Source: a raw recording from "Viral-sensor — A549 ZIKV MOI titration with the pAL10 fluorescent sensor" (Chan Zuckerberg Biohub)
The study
Live A549 human lung adenocarcinoma cells carrying a fluorescent Zika-virus sensor were imaged over time on a Dragonfly confocal, in an uninfected control well and in wells given Zika virus at MOI 0.2, 1 or 5.

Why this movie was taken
It is one of 16 fields from the MOI 1 well (05), part of a viral-sensor timelapse collection, and was not chosen for what it shows. Left: pAL10 fluorescence (white). Right: label-free phase of the same field, one plane. From general knowledge, not the record, flavivirus sensors of this kind are anchored in the endoplasmic reticulum and move into the nucleus once cut by the viral protease. 100 frames, 30 min apart, 0 to 49.5 h after the first frame; time since infection is not recorded. 0.412 µm per pixel. Fluorescence is a projection that may not span the whole cell depth, shown at fixed contrast with gamma 0.7; the brightest parts can saturate. Bleaching, drift and focus are uncorrected. Fields of one well can overlap and are not independent replicates.

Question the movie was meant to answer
Do the sensor's brightness and location, and the cells' shape and number, change over time at this virus dose, and if so when and in which cells?

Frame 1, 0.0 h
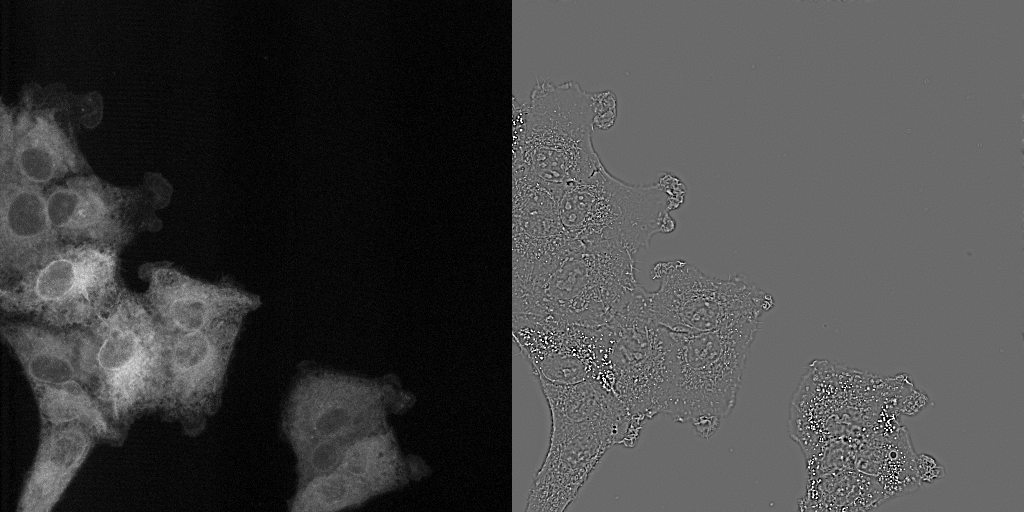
These A549 cells, an epithelial line from human lung adenocarcinoma, grow as cohesive islands, and each carries pAL10, a reporter meant to reveal Zika virus at work inside it. In other studies, flavivirus RNA is translated at the endoplasmic reticulum (ER) into one polyprotein, which the viral NS2B-NS3 protease and host enzymes cut up; the same membranes are then remodelled into replication sites. Sensors of this type sit in the ER until that protease cuts them, freeing the fluorescent part to enter the nucleus. The experiment asks which cells make this switch, when, and whether damage follows.

At this first frame the sensor looks largely uncut: pAL10 fills a mesh-like cytoplasm, rings the nuclear envelope, which is continuous with the ER, and leaves the nuclei darker. The modest haze over some nuclei probably comes from ER above and below them in the projection. Brightness differs between neighbours, most likely through uneven expression, so location is the safer readout. The cells look healthy, spread flat and joined, pushing ruffled, ER-poor lamellipodia into open space; several hold dense granules, perhaps vesicles or lipid droplets. None is rounded. Some may already be infected, since protease activity must build up before the sensor can report it.

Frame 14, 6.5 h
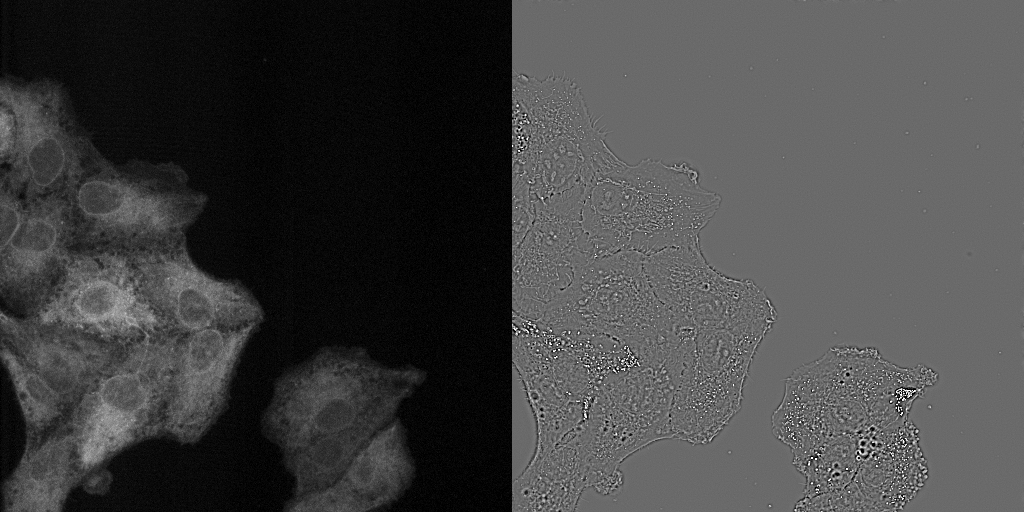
The island is still growing and remodelling, with no convincing sign that the protease has cut pAL10. One cell inside the upper island is rounded at 1.0 h, tethered by fine retraction fibres, with its sensor-filled ER pushed around a dark, irregular centre. This is most likely condensed chromosomes excluding the ER in mitosis. By 2.0 h the site holds flat cells with intact nuclei, probably its two daughters, so this rounding was division rather than virus-induced damage.

Elsewhere, cells move and spread as a sheet: the ruffled lobes give way to broader, smoother margins, and the cleft between upper neighbours fills in, which probably reflects crawling with junctions kept.

pAL10 still marks the reticular ER and nuclear rims. The brightest cells fade, so their nuclei stand out less, but this looks like ER thinning as cells spread, or bleaching, rather than nuclear import, since no nucleus clearly outshines its own cytoplasm. Infection may be absent or too early to detect.

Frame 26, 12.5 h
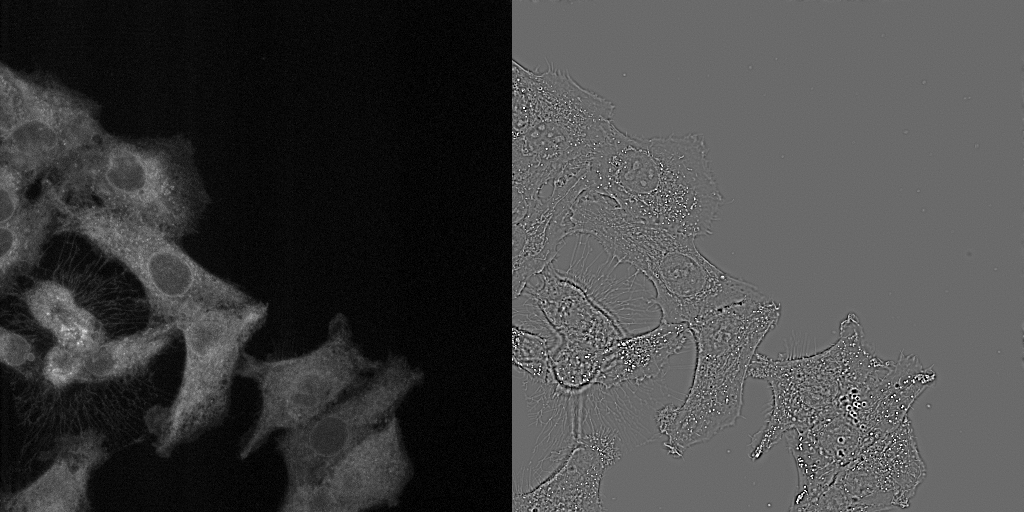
The island tears open because neighbouring cells enter mitosis one after another and pull in their edges; pAL10 gives no clear sign of viral protease activity in them. First, a cell in the middle rounds up at 10.5 h, its ER excluded from a dark bar that is probably a metaphase plate; by 11.5 h two small daughters with nuclei lie in its place. Both flanking cells are still flat then, with rimmed nuclei darker than their cytoplasm.

By 12.0 h both flanking nuclei have gone: the rims vanish and coarse, mottled pAL10 surrounds small irregular ER-free patches, as expected when the nuclear envelope breaks down around condensing chromosomes. Their margins are already retracting, and by 12.5 h they are compact bodies on fans of retraction fibres anchored where their edges had been. Actomyosin rounding with loosened adhesion would do this within an hour. Two neighbours dividing together is unusual but needs no virus. Their brighter pAL10 probably reflects ER packed into thicker cells.

The edge cells narrow, and the neighbouring island reaches them. One edge cell's nucleus now barely differs from its cytoplasm, which could be early import or overlying ER.

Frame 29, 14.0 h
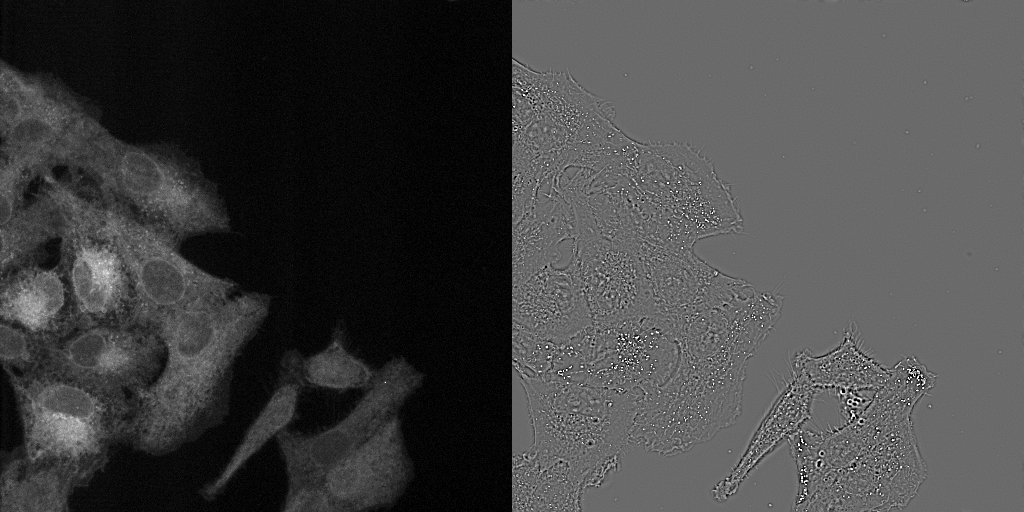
The island repairs its tear because the rounded cells leave mitosis and spread again. By 13.0 h, nuclei have re-formed in three compact, bright cells where the two had contracted. At least one therefore divided; the other may have left mitosis without dividing, or its second daughter may be hidden. They and the edge cell, which broadens its lamella, largely close the gap by 14.0 h.

The bright cells pack pAL10 on one side of the new nucleus. The nucleus nearest the free edge is already lobed and budded at 13.5 h, which suggests that chromosomes were gathered unevenly as its envelope re-formed. The packing fits ER still gathered after mitosis; virus-remodelled perinuclear ER is possible, but these nuclei stay darker than the adjacent ER, so cleavage is not evident.

In the separate group, one cell rounds by 13.0 h with an ER-free centre, probably chromosomes, and leaves two daughters by 13.5 h that re-spread by 14.0 h. The suspect edge-cell nucleus is again darker with a clear rim, which favours overlying ER over nuclear import.

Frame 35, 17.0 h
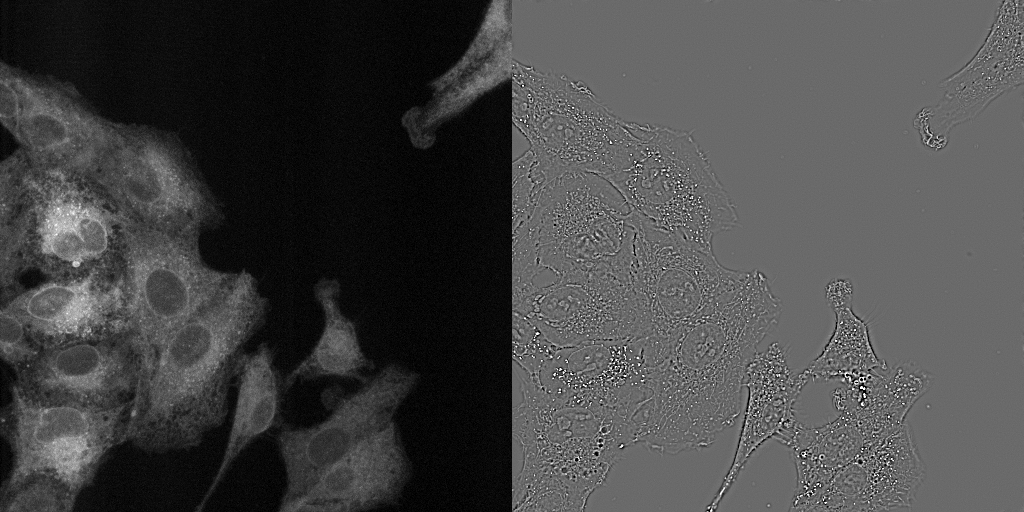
The island has largely sealed its tear, but three cells that came out of the 12-13 h mitoses keep pAL10-rich ER packed beside the nucleus. This is best read as a legacy of division: in an uninfected field, a strongly expressing cell also contracts, divides and leaves bright, ER-packed daughters for hours. A smaller neighbour from the earlier division does relax, its cluster loosening between 15.0 and 17.0 h.

In the uppermost cell, the nucleus that was lobed at 13.5 h shows an inward fold by 15.5 h and a deep cleft by 17.0 h, with the ER mass against the notch; a small ringed body beside it could be a micronucleus. Abnormal nuclear reassembly explains both. In other studies Zika does concentrate ER into perinuclear replication compartments (PMC10754076), so viral remodelling remains possible. These nuclei are brighter than those of flat neighbours but dimmer than their own ER, so slight import or overlying ER could explain them; cleavage remains unproven.

Elsewhere, the re-spread daughters polarise and separate, and a migrating cell enters behind a ruffling tip.

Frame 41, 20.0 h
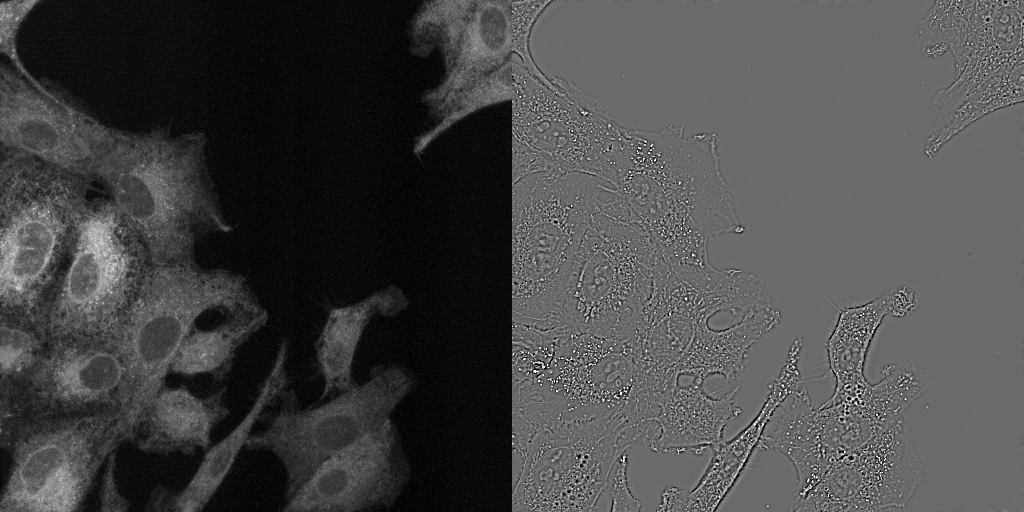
One edge cell divides within about an hour, again opening a local gap in the sheet. At 19.0 h it is narrowing but still has a nucleus. By 19.5 h it has contracted onto retraction fibres, with pAL10-filled ER around a dark, irregular centre, probably condensed chromosomes after nuclear-envelope breakdown. At 20.0 h two small bodies, probably its daughters, flank a new gap. Their even pAL10 signal more likely reflects thick, reorganising cytoplasm than cleavage. The sequence repeats that of the 12.0-13.0 h mitoses, so rapid retraction in this island is the ordinary mark of a dividing cell.

The two uppermost ER-packed cells keep their clusters, so this arrangement long outlasts rounding. A third cell gathers ER on one side of its nucleus, which is notched around 19.0 h but rounder by 20.0 h, so the indentation can be reversible. Viral remodelling remains possible, but all these nuclei stay dimmer than their adjacent ER, leaving protease activity unproven.

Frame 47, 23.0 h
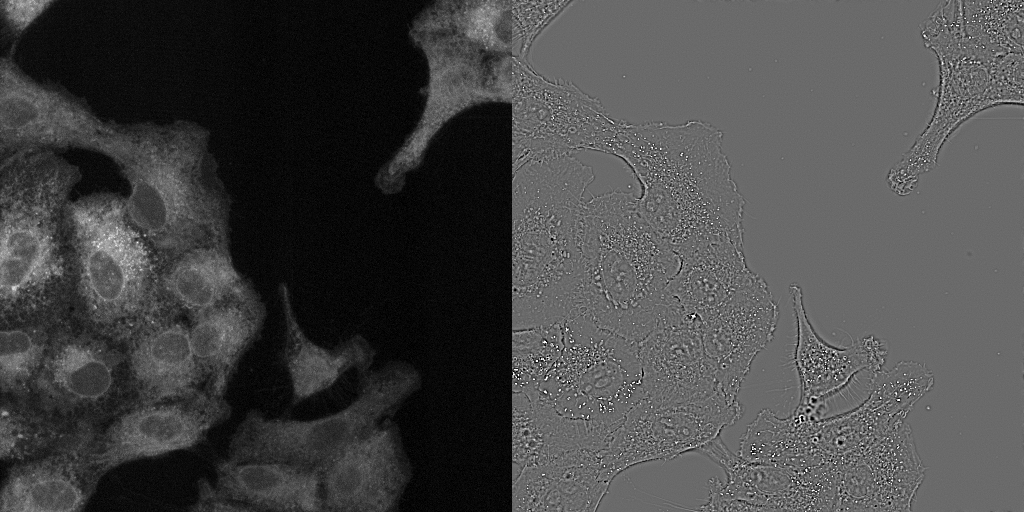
A second edge cell divides, and the island closes around its daughters. This large cell is still flat with a nucleus at 20.5 h. By 21.0 h it has contracted onto retraction fibres around a dark, bar-like, ER-free zone, probably chromosomes in metaphase or early anaphase. Two small daughters lie there at 21.5 h, then spread and meet their neighbours, largely sealing the gap by 23.0 h.

pAL10 looks almost even across the newborn cells, but rims and darker nuclei emerge as they flatten. Cells from the 20.0 h division show the same sequence, supporting thickness and nuclear-envelope reassembly over sensor cleavage.

The two uppermost ER-packed cells keep their clusters, and the one nearer the edge looks more granular. Viral remodelling or ER stress could cause this, but its nucleus stays dark and rimmed, without evident import.

Elsewhere, one motile cell repeatedly repolarises, and the separate group extends a ruffling protrusion. Division and migration continue, with no clear virus-induced death.

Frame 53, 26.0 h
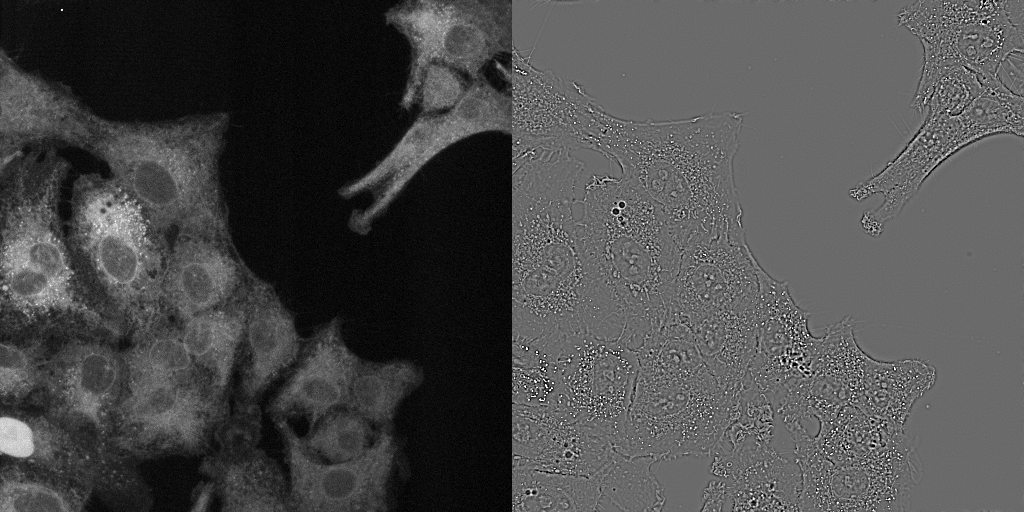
One cell now gives the first strong candidate for viral protease activity. At the island's edge, a dim, punctate cytoplasm comes into view first, then from 24.5 h a very bright, smooth oval; phase shows no rounded body there at 26.0 h. This fits a flat cell whose nucleus has accumulated cut pAL10 while its ER has lost it. The cell is still partly out of view, so neither when the sensor moved nor how it got there was seen.

The ER-packed cell nearer the edge develops its first round, pAL10-free inclusion at 25.0 h and several by 26.0 h. They are probably vacuoles or lipid droplets, and the nucleus stays dark and rimmed, so infection remains unproven there.

Migration also closes the sheet: the motile cell stretches out, touches the island around 24.5 h, withdraws its opposite process and joins it by 26.0 h, bridging to the lower group. Proliferation continues: in the upper group a cell rounds around 24.5 h and probably divides by 25.0 h, and in the lower group a dim cell pulls in onto long retraction fibres by 24.0 h, with two small cells, probably its daughters, there by 25.5 h.

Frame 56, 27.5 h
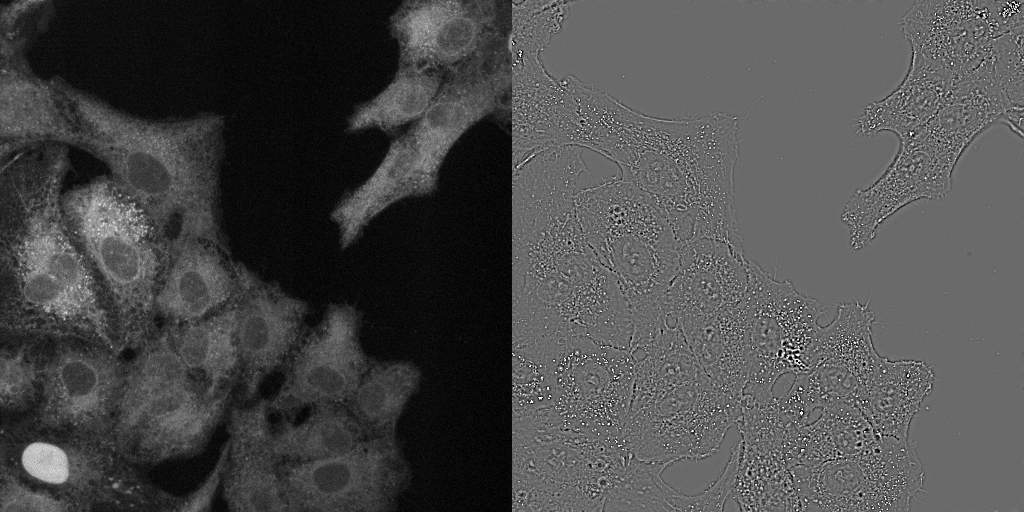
The strongest candidate for viral protease activity now looks convincingly nuclear. As the cell moves fully into view by 26.5 h, its pAL10 forms a complete, smooth oval the size of neighbouring nuclei, beside dim cytoplasm, while phase still shows a flat cell. This fits sensor cut from the ER and retained in the nucleus, and the cell survives that state for these hours. Its exceptional brightness suggests high expression as well, and because the switch was never seen, a cell with abnormally nuclear sensor from the start remains possible.

Neighbours touching it keep dark nuclei, so there is no sign of spread. The ER-packed cell nearer the edge loses its pAL10-free holes between 26.0 and 27.5 h, yet round bodies persist in phase. Those inclusions were probably covered by ER or shifted rather than dissolved, which weakens them as evidence of progressive vacuolation.

In the upper group, the small cell from the recent division flattens and sends out a new process, while its neighbour's forked process merges and broadens, so motility remains healthy.

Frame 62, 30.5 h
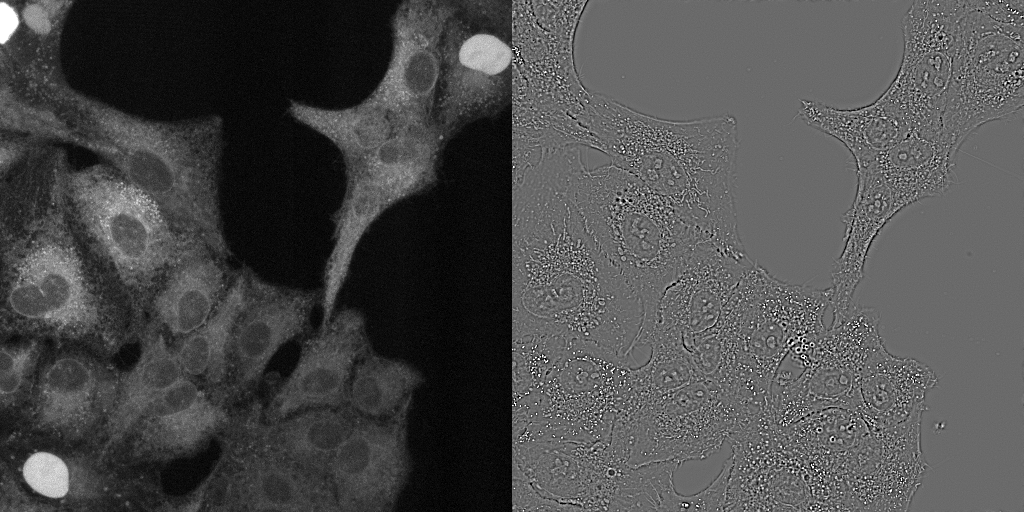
More cells now look positive for viral protease activity, so the first bright nucleus is no longer an isolated oddity. In the upper group, a second cell enters the field from 28.0 h, and by 30.5 h its pAL10 fills a sharp oval nucleus far brighter than its dim cytoplasm. A third intense nucleus appears at the opposite edge from 29.5 h. Beside it lies a fourth, moderate one, partly in view from 28.0 h: pAL10 already fills it above a dim, punctate cytoplasm, and by 30.5 h it is about 40% brighter, as expected if cut sensor is still accumulating. None was in view before 24.5 h, which fits infection taking time to build up. All arrive with nuclear sensor, so the start of the switch remains unseen.

The first positive cell stays flat, as does the second, so nuclear sensor does not mean prompt death. The ER-packed cells keep dark nuclei, and the one nearer the edge redistributes its cap around the nucleus, weakening the idea that packing leads to cleavage.

The upper group's leading cell draws out a tapering process with a ruffling tip, touches the island around 29.5 h and holds on, joining the two groups, while a neighbour extends a second arm.

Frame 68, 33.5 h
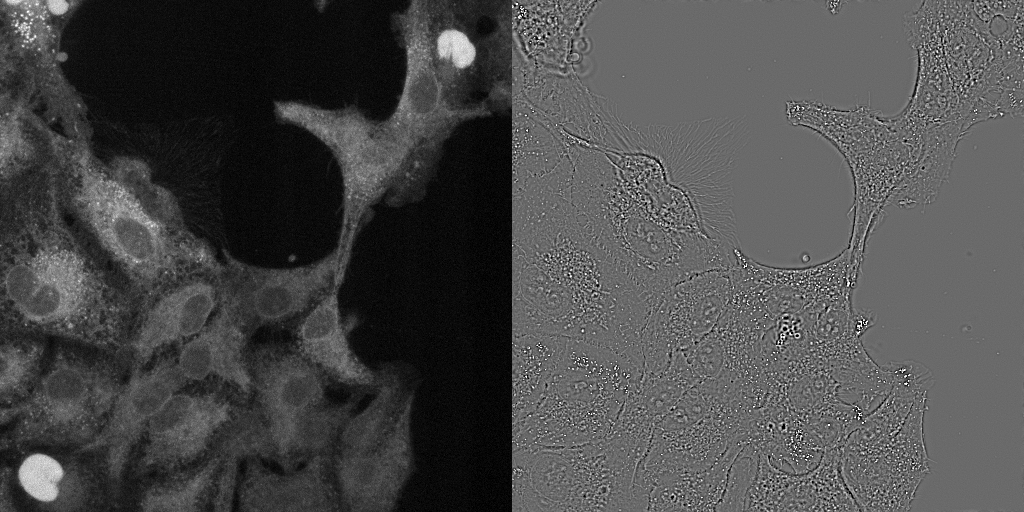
The pAL10-positive cells hold their state: both clearly visible bright nuclei, smooth ovals at 30.5 h, are notched by 33.5 h, but nuclei with uncut sensor in this sheet also notch, so this is not specific to infection. The moderate fourth nucleus keeps brightening, by about another 40% to 33.0 h, which favours continuing accumulation of cut sensor, although compaction could contribute. The third intense nucleus slips out of view between 33.0 and 33.5 h and brilliant puncta take its place. Phase shows a contracted, granular body there, so stress is possible.

A dim edge cell also contracts, probably to divide. Its nucleus is dark and intact at 32.5 h; by 33.0 h the nucleus has vanished and the margin is withdrawing, and at 33.5 h a lobed, compact body lies against the ER-packed cell, trailing a broad fan of retraction fibres. No detectable nuclear import preceded it.

Meanwhile a cell from the upper group squeezes its body along the bridge, its rimmed nucleus reaching the island by 33.0 h, while a thin strand still links the groups.

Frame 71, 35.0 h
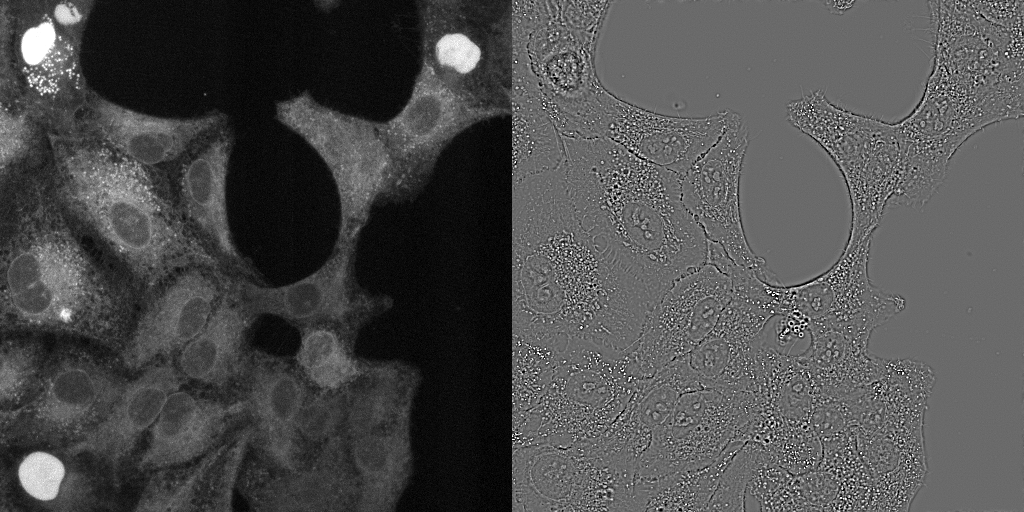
The dim edge cell that contracted at 33.5 h completes its division. By 34.0 h two cells with nuclei lie where it had been, already spread over the fan of retraction fibres, which probably served as adhesive tracks for re-spreading. By 35.0 h both are flat and joined, with pAL10-rimmed dark nuclei, so neither daughter shows detectable protease activity.

The two clearest pAL10-positive nuclei lose their notches, the lower by 34.0 h and the upper group's by 35.0 h. Reversible indentation argues against early nuclear collapse, and both cells stay flat. The fourth nucleus is now about twice as bright as when it came into view at 28.0 h, the nearest this field has come to showing the switch in progress.

The third intense nucleus is back in view from 34.0 h. Its cell packs brilliant puncta beside it, possibly aggregated or lysosomal sensor, and phase shows a compact granular centre, so stress remains possible.

The cell that crossed the bridge contracts by 34.5 h, opening a hole beside it. Its nucleus is still faintly visible, so mitotic entry is only a guess.

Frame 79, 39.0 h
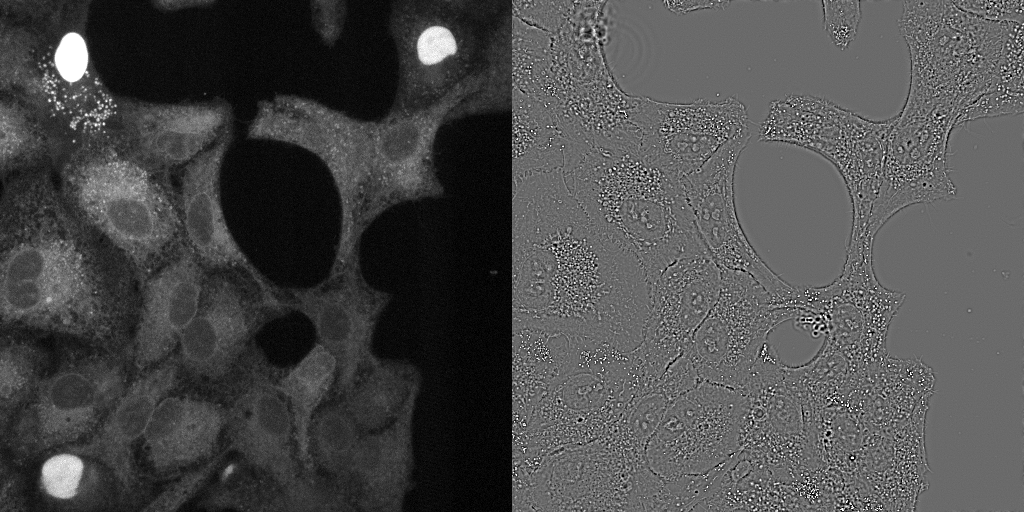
The infected-looking state is holding without visible spread: the three intense pAL10-positive nuclei stay bright through 39.0 h, while touching neighbours keep dark, rimmed ones. The fourth nucleus brightens further to 36.0 h and then leaves the field. The upper group's positive nucleus is indented again, so this looks like recurring deformation rather than collapse. The third cell's bright puncta, packed beside its nucleus at 35.0 h, disperse through its cytoplasm, which suggests mobile vesicles, perhaps lysosomes, more than a fixed aggregate. The granular body I took for this cell's stressed centre slides past the nucleus and away from the puncta, so it is probably a separate object lying on the cell.

The ER-packed cell nearer the edge gathers its granular ER more tightly around a dark nucleus, again without detectable import. A thinner edge neighbour's nucleus becomes indented as its ER shifts toward the free margin.

The bridge-crossing cell keeps its nucleus and draws out a tail instead of dividing, which argues against my mitotic guess; the hole beside it persists. Above, the upper group's lamella advances until only a narrow gap separates it from the island.

